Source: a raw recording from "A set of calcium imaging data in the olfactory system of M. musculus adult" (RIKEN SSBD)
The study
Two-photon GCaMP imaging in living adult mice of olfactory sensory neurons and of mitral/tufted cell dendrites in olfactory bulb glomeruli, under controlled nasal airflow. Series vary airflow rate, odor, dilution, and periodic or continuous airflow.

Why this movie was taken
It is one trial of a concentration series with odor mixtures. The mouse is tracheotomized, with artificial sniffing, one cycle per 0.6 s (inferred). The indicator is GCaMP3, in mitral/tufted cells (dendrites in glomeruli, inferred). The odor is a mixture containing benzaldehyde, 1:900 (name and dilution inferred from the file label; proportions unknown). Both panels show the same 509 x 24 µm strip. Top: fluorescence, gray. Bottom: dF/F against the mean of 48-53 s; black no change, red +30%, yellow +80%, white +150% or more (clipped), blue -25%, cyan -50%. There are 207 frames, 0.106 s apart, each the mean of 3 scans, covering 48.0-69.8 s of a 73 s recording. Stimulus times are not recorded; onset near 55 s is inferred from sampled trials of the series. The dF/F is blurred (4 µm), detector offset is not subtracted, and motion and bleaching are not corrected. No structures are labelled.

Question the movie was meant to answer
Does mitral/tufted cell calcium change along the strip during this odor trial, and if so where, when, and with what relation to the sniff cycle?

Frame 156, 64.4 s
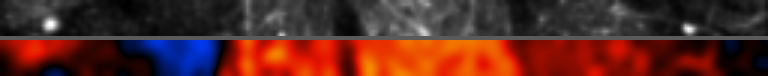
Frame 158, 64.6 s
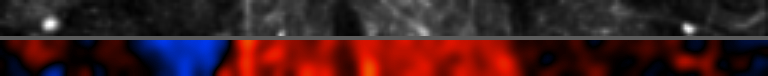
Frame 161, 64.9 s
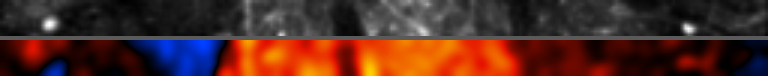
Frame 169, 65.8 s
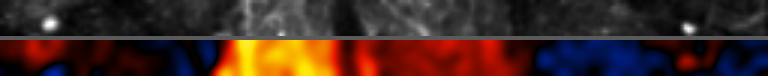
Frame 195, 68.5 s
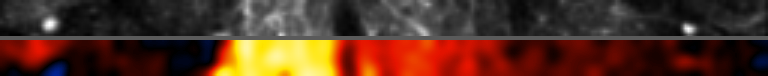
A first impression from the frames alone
A glomerulus answers twice: a brief burst at onset, about 7 s of quiet, then a larger response that ramps up and outlasts the mid-strip response. Seen: the inner tufts burst at 55.1-55.9 s and return to or slightly below baseline (3-8% low) from about 57 to 63 s. They restart at 63.9 s and build cycle by cycle, from crests near 12% to about 120%, with rising troughs. They are still high when the movie ends. The restart begins as the mid-strip tufts step down, and the last response is larger than the first. Inference: an odor-off response, rebound after released lateral inhibition, or a slowly clearing mixture component reaching a sensitive receptor at low concentration. In the last case, high concentration would silence the sensory neurons early (depolarization block or antagonism by another component) and washout would bring them back through their working range. That idea predicts a gradual ramp, while simple synaptic rebound would normally be brief. The movie cannot separate these, and odor offset is not recorded.

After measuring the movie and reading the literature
Strong odor silences glomerulus; it returns half-cycle shifted
In the one strong-odor trial available, one mouse olfactory-bulb glomerulus fired briefly, lost even its airflow rhythm for several seconds, and about 2-3 s after the apparent odor end came back more strongly, peaking about half a sniff away from its own resting rhythm in all ten sniffs measured.

This rests on one strong-odor trial, with no repeat, no valve times and no dilution step of the same mixture. The activity pattern is seen; its cause is untested.

Several glomeruli lie side by side. B, left of the dark gap beside the mid-strip, bursts at odor onset, falls silent by about 57 s, restarts at 63.2-63.8 s and builds to a response larger than the first. The first reader was right except that the restart trails the mid-strip's step-down by more than a second. Landmarks barely move and neighbours behave oppositely across sharp borders.

At rest the glomeruli measured carry a small rhythm at the sniff period. In B it drops to the noise floor during the quiet, while region F keeps its own. Neighbour A follows later and less completely: some rhythm remains, and the restart is weak. The only other movie, weaker and under another odor label, shows A and B answering every sniff until about 61 s, then undershooting without restart. There too the rhythm disappears for about a second afterwards, so its loss alone does not mark strong-odor block.

Apparent odor end is about 61 s in both movies (inferred). The mid-strip decays more slowly in the strong trial, suggesting lingering odor. I favour silencing by strong odor, released as odor clears, either in sensory neurons, which can burst and then fall silent, or through bulb inhibition. Simple rebound is less likely, because the ramp lasts about 5 s and overtakes the onset burst. Off responses themselves are known.

The least expected feature is timing within the sniff. On return B sits more than 135 deg from its resting phase in 10 of 10 cycle windows, as does A, against 0 of 10 beyond 90 deg in C, D and F. After the weaker odor the count is 0 of 10 beyond 90 deg for both A and B. Windows overlap, so this is one sustained event per glomerulus. Ramp, frame averaging and indicator floor do not produce it. Odor-evoked shifts of 42-76 deg also occur in the mid-strip, so shift as such is ordinary; its size after odor is not explained by simple washout, which in one form even predicts the opposite drift.

I found no report of this combination, but the source paper could not be read and the file label implies its figure may plot the trial. Decisive tests are repeats with valve times, dilutions of the same mixture, single components, and sensory-axon imaging in B: a sensory block predicts that the axons also fall silent and return shifted; bulb inhibition predicts that they keep responding.

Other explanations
1. Release from lateral or glomerular inhibition (about 0.25). For: PMC11908152 explains falling M/T glomerular output this way; B rises as C falls. Against: r = -0.96 at 62-69.4 s only reflects two opposite trends, and at 57-61 s r is -0.27; the ramp lasts about 5 s and exceeds the burst. Inhibition could still cause the early silence.
2. Antagonism, or a slow-clearing or late-arriving mixture component with its own phase (about 0.2). For: it would account for a different phase. Against: components untested.
3. Intrinsic off response (about 0.08). Against: no restart in A or B after the weaker odor (0 of 1 movie). Odor specificity leaves it open.
4. M/T depolarization block. Calcium would be expected to stay high, but it is below baseline (inference).
5. Adaptation that wears off while odor remains. Not separable from washout without repeats.
6. Spontaneous or state change (about 0.05): no repeat to exclude it.
7. Artefact (under 0.02): checks.

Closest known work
Nearest opened: PMC7198493. Mouse olfactory sensory neurons burst, fall silent under sustained depolarization, and a hyperpolarizing pulse restores them. Same burst-silence-recovery motif; differs in being isolated cells, chiefly lacking OMP, with heterozygotes keeping firing.
PMC11908152 (opened): nearly half of M/T glomeruli rise then fall with concentration, explained by inhibition. No restart or phase in the passages read.
PMC4219419 (opened): mitral cells occasionally show off responses; none detected in almost 1000 external tufted cell-odor pairs.
PMC3578271 (opened): transient juxtaglomerular off cells whose latency follows odor duration.
PMC6397952 (opened): M/T cells selective for concentration decrements on single sniffs.
PMC8059884 (opened): slow and prolonged glutamate dynamics onto M/T cells; no restart in the passages read.
PMC4672005 (opened): M/T profiles change with concentration and adaptation; no restart in the passages read.
PMC3610170 (opened): apparent off responses from sniff bursts in awake mice; here sniffing is artificial and regular.
PMC7335155 (opened): antagonism in sensory neurons; no post-odor recovery in the passages read.
PMC3098702 could not be opened.
Left as new: restart of a silenced glomerular tuft about half a cycle from its resting phase, in one trial.

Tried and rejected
Drift, saturation, repeated frames.
Averaging: each frame is the mean of 3 scans at 0.106 s, giving about 5.7 frames per 0.6 s cycle, well sampled; averaging acts on all regions alike, so it cannot shift B and A but not C, D and F. The strip is one optical plane with no depth projection.
Excerpting: the clip ends at 69.8 s with B still high, so the end of the response is not seen.
Ramp-made phase error: a synthetic baseline-phase rhythm on B's real ramp is recovered at -29 to -31 deg (true -31).
Low-calcium indicator floor hiding the rhythm: after the weaker odor B shows 0.045 amplitude at a mean of -0.25, deeper than the strong-trial quiet (-0.10 to -0.14) where it is 0.004.
Light from C: B peaks at 170 deg, C at 63 deg (66.6-68.4 s), with a dark gap between.
Not resolved: B's burst crests are at 339 and 238 deg, so only the first matches its resting phase. Bootstrap errors in a check come from one trial and understate trial-to-trial error.
Could not run: repeats, blank air, dilutions of the same mixture, components.

